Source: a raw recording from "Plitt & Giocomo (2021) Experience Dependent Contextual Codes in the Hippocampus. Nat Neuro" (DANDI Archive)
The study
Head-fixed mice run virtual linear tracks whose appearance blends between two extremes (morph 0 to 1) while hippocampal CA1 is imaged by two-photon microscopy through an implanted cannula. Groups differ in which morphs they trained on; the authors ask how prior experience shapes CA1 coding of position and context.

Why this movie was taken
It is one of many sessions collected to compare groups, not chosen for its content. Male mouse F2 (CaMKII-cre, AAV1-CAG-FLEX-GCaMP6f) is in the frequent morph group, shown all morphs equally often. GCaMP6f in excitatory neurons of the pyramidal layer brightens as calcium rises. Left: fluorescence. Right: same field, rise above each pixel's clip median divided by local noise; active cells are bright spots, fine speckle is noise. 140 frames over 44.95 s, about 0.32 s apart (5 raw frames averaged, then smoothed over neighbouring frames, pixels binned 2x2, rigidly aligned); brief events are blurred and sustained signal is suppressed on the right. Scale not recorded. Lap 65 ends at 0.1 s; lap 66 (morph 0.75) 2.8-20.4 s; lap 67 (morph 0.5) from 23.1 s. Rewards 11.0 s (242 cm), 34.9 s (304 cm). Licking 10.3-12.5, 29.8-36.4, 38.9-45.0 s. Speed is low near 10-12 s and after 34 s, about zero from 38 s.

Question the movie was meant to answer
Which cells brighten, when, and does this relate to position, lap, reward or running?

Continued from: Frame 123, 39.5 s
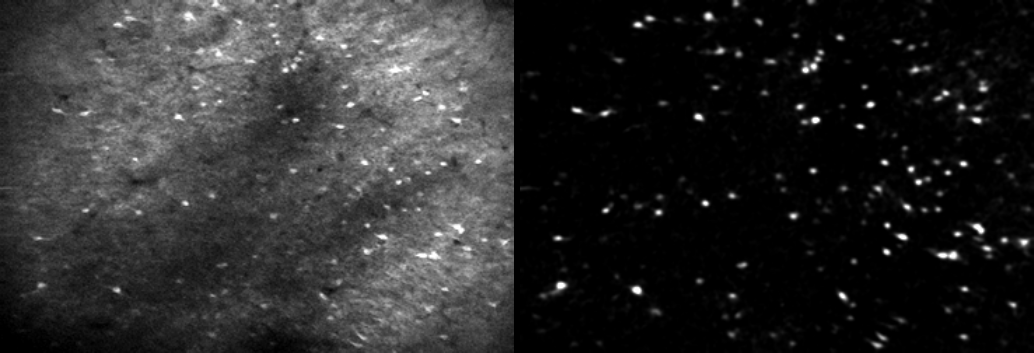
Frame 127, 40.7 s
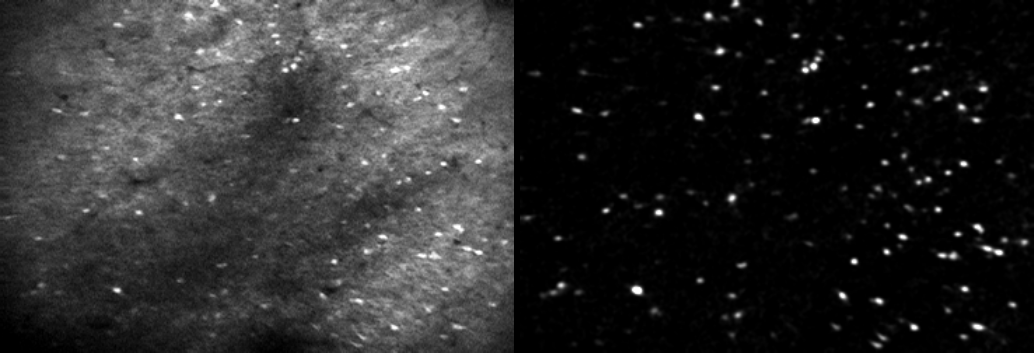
CA1 keeps recruiting pyramidal neurons while the mouse sits still and licks, but losses now offset gains. The two linked upper-left cells come apart: the right-hand one has lost half its signal by 40.1 s, while the left-hand one is still bright at 40.4 s, so they follow separate firing. A lower-left cell and several in mid-field fade, consistent with calcium clearing after the 39.1 s burst. Others replace them in steps, mostly at lower right: one cell jumps by 39.8 s, another goes from silent at 39.5 s to bright by 40.1 s, bottom-edge cells follow, and a close neighbour of an already active cell catches up by 40.4 s.

Mid-field, one cell brightens mainly at 40.7 s. It appears to be the cell that led there at 29.8-31.4 s, while the mouse ran from about 190 to 225 cm, and a lower-right cell active around the 34.9 s reward also fires again. Running cells that return when the animal is elsewhere and still are what reactivation in ripples would produce, although few do so here. Ripples remain unmeasured, and in other head-fixed mice they were about 70% rarer during facially active than quiet immobility [PMC13400744], so licking leaves this uncertain.

Many cells stay bright throughout, including one at lower left, so some probably fire repeatedly. Because active cells turn over without running, staggered turnover alone is weak evidence for place fields.

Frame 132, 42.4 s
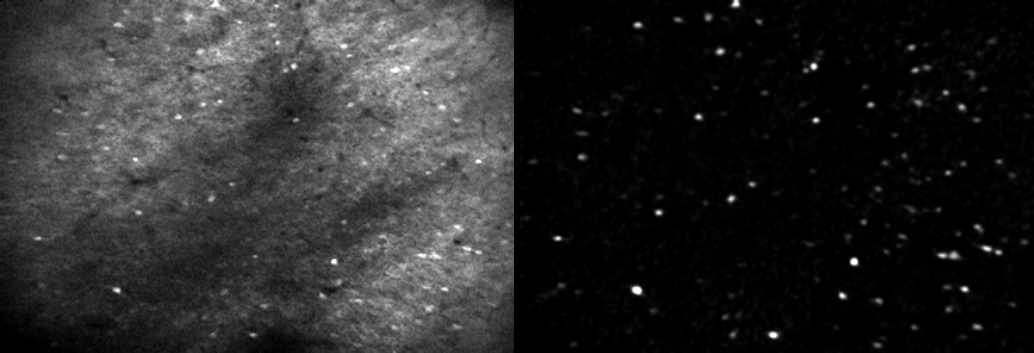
CA1's broad recruitment is now lapsing, with far more pyramidal neurons losing calcium than gaining it, although the mouse is still stationary and licking. Many right-hand cells dim smoothly from 41.1 s and are weak by 42.0-42.4 s, the gradual decline expected when shared firing stops and GCaMP6f calcium clears. Neither immobility nor licking therefore sustains the large active set by itself. Intermittent population bursts, possibly ripple-associated, would explain both the stepwise build-up and this lull.

The quieting is selective. The bright lower-left cell and one right of centre below mid-field stay strong, probably through continued firing, while the mid-field cell that rose at 40.7 s holds until 41.4 s and then fades. The clearest recruit is a bottom-edge cell, barely visible at 41.4 s and among the strongest by 42.0 s, probably through its own burst; a far-left cell strengthens more modestly. These mixed outcomes argue against a uniform focal shift.

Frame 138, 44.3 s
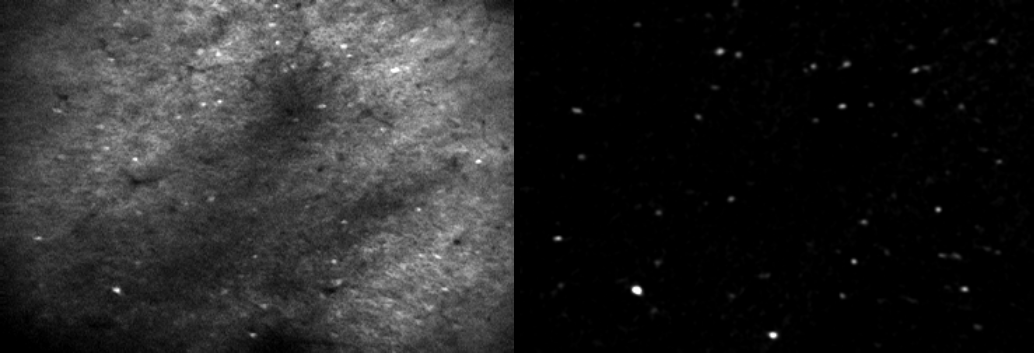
CA1 settles towards sparse activity while the mouse remains stationary and licking, as the calcium left by the broad recruitment clears. Most right-hand cells dim together, steepest between 42.7 and 43.3 s, and few are more than faint by 44.3 s. The cell right of centre that had seemed sustained now fades too, so its firing probably stopped or slowed. No new population burst appears, which supports intermittent shared drive rather than a steady effect of stopping or licking.

Individual pyramidal neurons still fire on their own schedules. The mid-field cell that had faded after 41.4 s strengthens again to 43.0 s, which needs fresh firing, then is weaker by 43.7 s. At right, one cell fades, then recovers by 44.0-44.3 s, probably through a fresh burst. Right of the dark patch, one cell rises from near silence between 43.7 and 44.0 s and another above it follows at 44.3 s. The lower-left and bottom-edge cells outlast the rest, suggesting repeated firing; with the mouse stationary, such persistence could reflect a location held constant, as place cells can do in immobile mice [PMC13400744], but one stop cannot show that.

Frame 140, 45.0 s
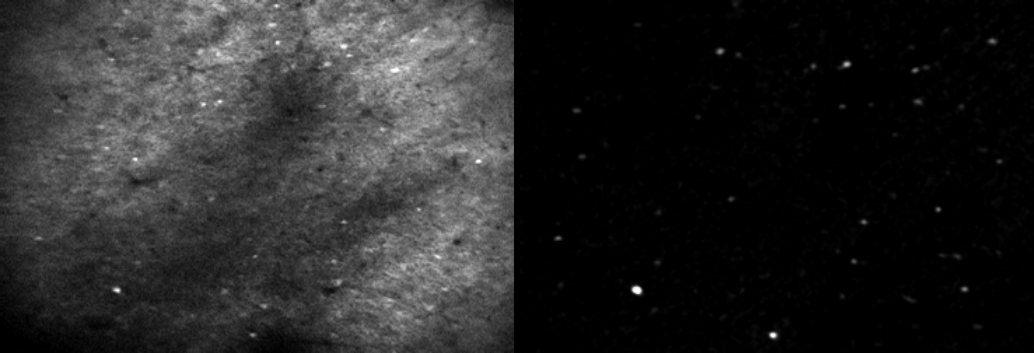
CA1 ends the clip nearly quiet: the remaining pyramidal neurons mostly lose calcium together and no new population burst follows, although the mouse is still stationary and licking. A cell just right of the dark patch, bright at 44.3 s, is already much dimmer by 44.6 s, so its firing was brief. One cell above it strengthens by 44.6 s and holds, an isolated exception. The lower-left and bottom-edge cells stay strong while others fade, so they probably keep firing; a held location, continued licking or each cell's own drive could explain this.

Across the clip, small sets of cells took turns during running, as place cells would, while broad recruitment came at pauses after reward, but with different delays, almost entirely different cells and without lasting through the stop. That favours intermittent bursts over a fixed response to reward, licking or immobility. Repetition, the test for place fields, fails here: among roughly 80 cells strongly active on the shared stretch of lap 66 and 115 on lap 67, only three are active on both and none at the same position. Two laps cannot say whether the morph change or lap-to-lap unreliability is responsible.

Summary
CA1 pyramidal neurons combine CA3 and entorhinal input under local inhibition, so few fire strongly at once; GCaMP6f reports the resulting calcium. While the mouse ran lap 66 (2.8-20.4 s), small scattered sets brightened and faded in turn, as place cells with successive fields would. Turnover continued between laps and through lap 67 (from 23.1 s), including the lick bout from 29.8 s, so neither licking nor being within a lap set each cell's timing.

Broad recruitment came at pauses. More than a dozen cells rose together at 11.3-11.6 s, just after the 11.0 s reward at 242 cm, and faded by about 13.6 s. After the 34.9 s reward at 304 cm activity fell to a minimum while the mouse stood there, then built from 36.9 s as it crept to 311 cm and stopped, and spread to dozens of cells by 39.5 s, with a step at 39.1 s. It lapsed from 41.1 s and was nearly gone by 45.0 s, although the mouse remained still and licking. The two recruitments shared at most one cell out of about 45 and 85. Intermittent population bursts, possibly ripple-associated, fit best, but ripples were not measured. The tissue between active cells looked the same in both laps, so a change of focal plane is unlikely.

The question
Partly. The movie shows which cells brighten and when. Staggered handover during running (5.8-10.3, 14.6-19.4, 24.9-34.0 s) is compatible with position coding, but elapsed time and expectation fit too, and the sequence did not repeat. Over the shared first 311 cm, 82 cells were strongly active in lap 66 and 115 in lap 67; three were in both, none at the same place. The cells that led the approach to 242 cm in lap 66 were silent when the mouse passed it at about 32.1 s. Another session of this mouse gave 15 shared cells between two laps with about 185 active in each, 11 at the same place; a session of mouse R4 gave 26 of 62 and 50. So the near-absence of repetition is real for strong signals, but two laps cannot separate remapping between morph 0.75 and 0.5 from cells that skip laps.

Broad recruitment follows both rewards (11.3-12.0, 36.9-41 s), yet the delay and the cells differ and it ends while the mouse is still stationary (42.0-45.0 s), so reward, licking or stopping alone does not explain it; in the other session of this mouse, activity fell after both rewards. Cells rising before 11.0 and 34.9 s cannot be responding to delivery.

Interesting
Two cells, one at lower left (from 39.1 s) and one at the bottom edge (from 41.7 s), outlast the population decline and remain strong at 45.0 s. They could represent a held location, since CA1 place cells keep coding location in immobile mice [PMC13400744], or prolonged reward state. The persistence is clear; its meaning is not. Compare stops at different positions over many laps.

A mid-field cell that led at 29.8-31.4 s, while the mouse ran from about 190 to 225 cm, fires again at 41.1 and 43.0 s with the mouse still at 311 cm. It may be a place cell reactivated in a ripple, but it is one of very few cells to return. Record field potentials together with imaging.

Several adjoining cells beside the dark patch brighten in quick succession at 31.4-32.7 s, then fade unevenly. Shared local input could link them, but chance is a strong alternative, since recent imaging found no such clustering [PMC12933062]. Test whether neighbours correlate above shuffled controls over many laps.

A few left-hand cells, including a close pair, stay bright in the fluorescence throughout, varying by about 4-6%, with little matching signal in the median-subtracted view. They could fire tonically or have high resting fluorescence from heavy indicator expression, perhaps with filled nuclei. Check nuclear filling at high magnification and use electrical recording.

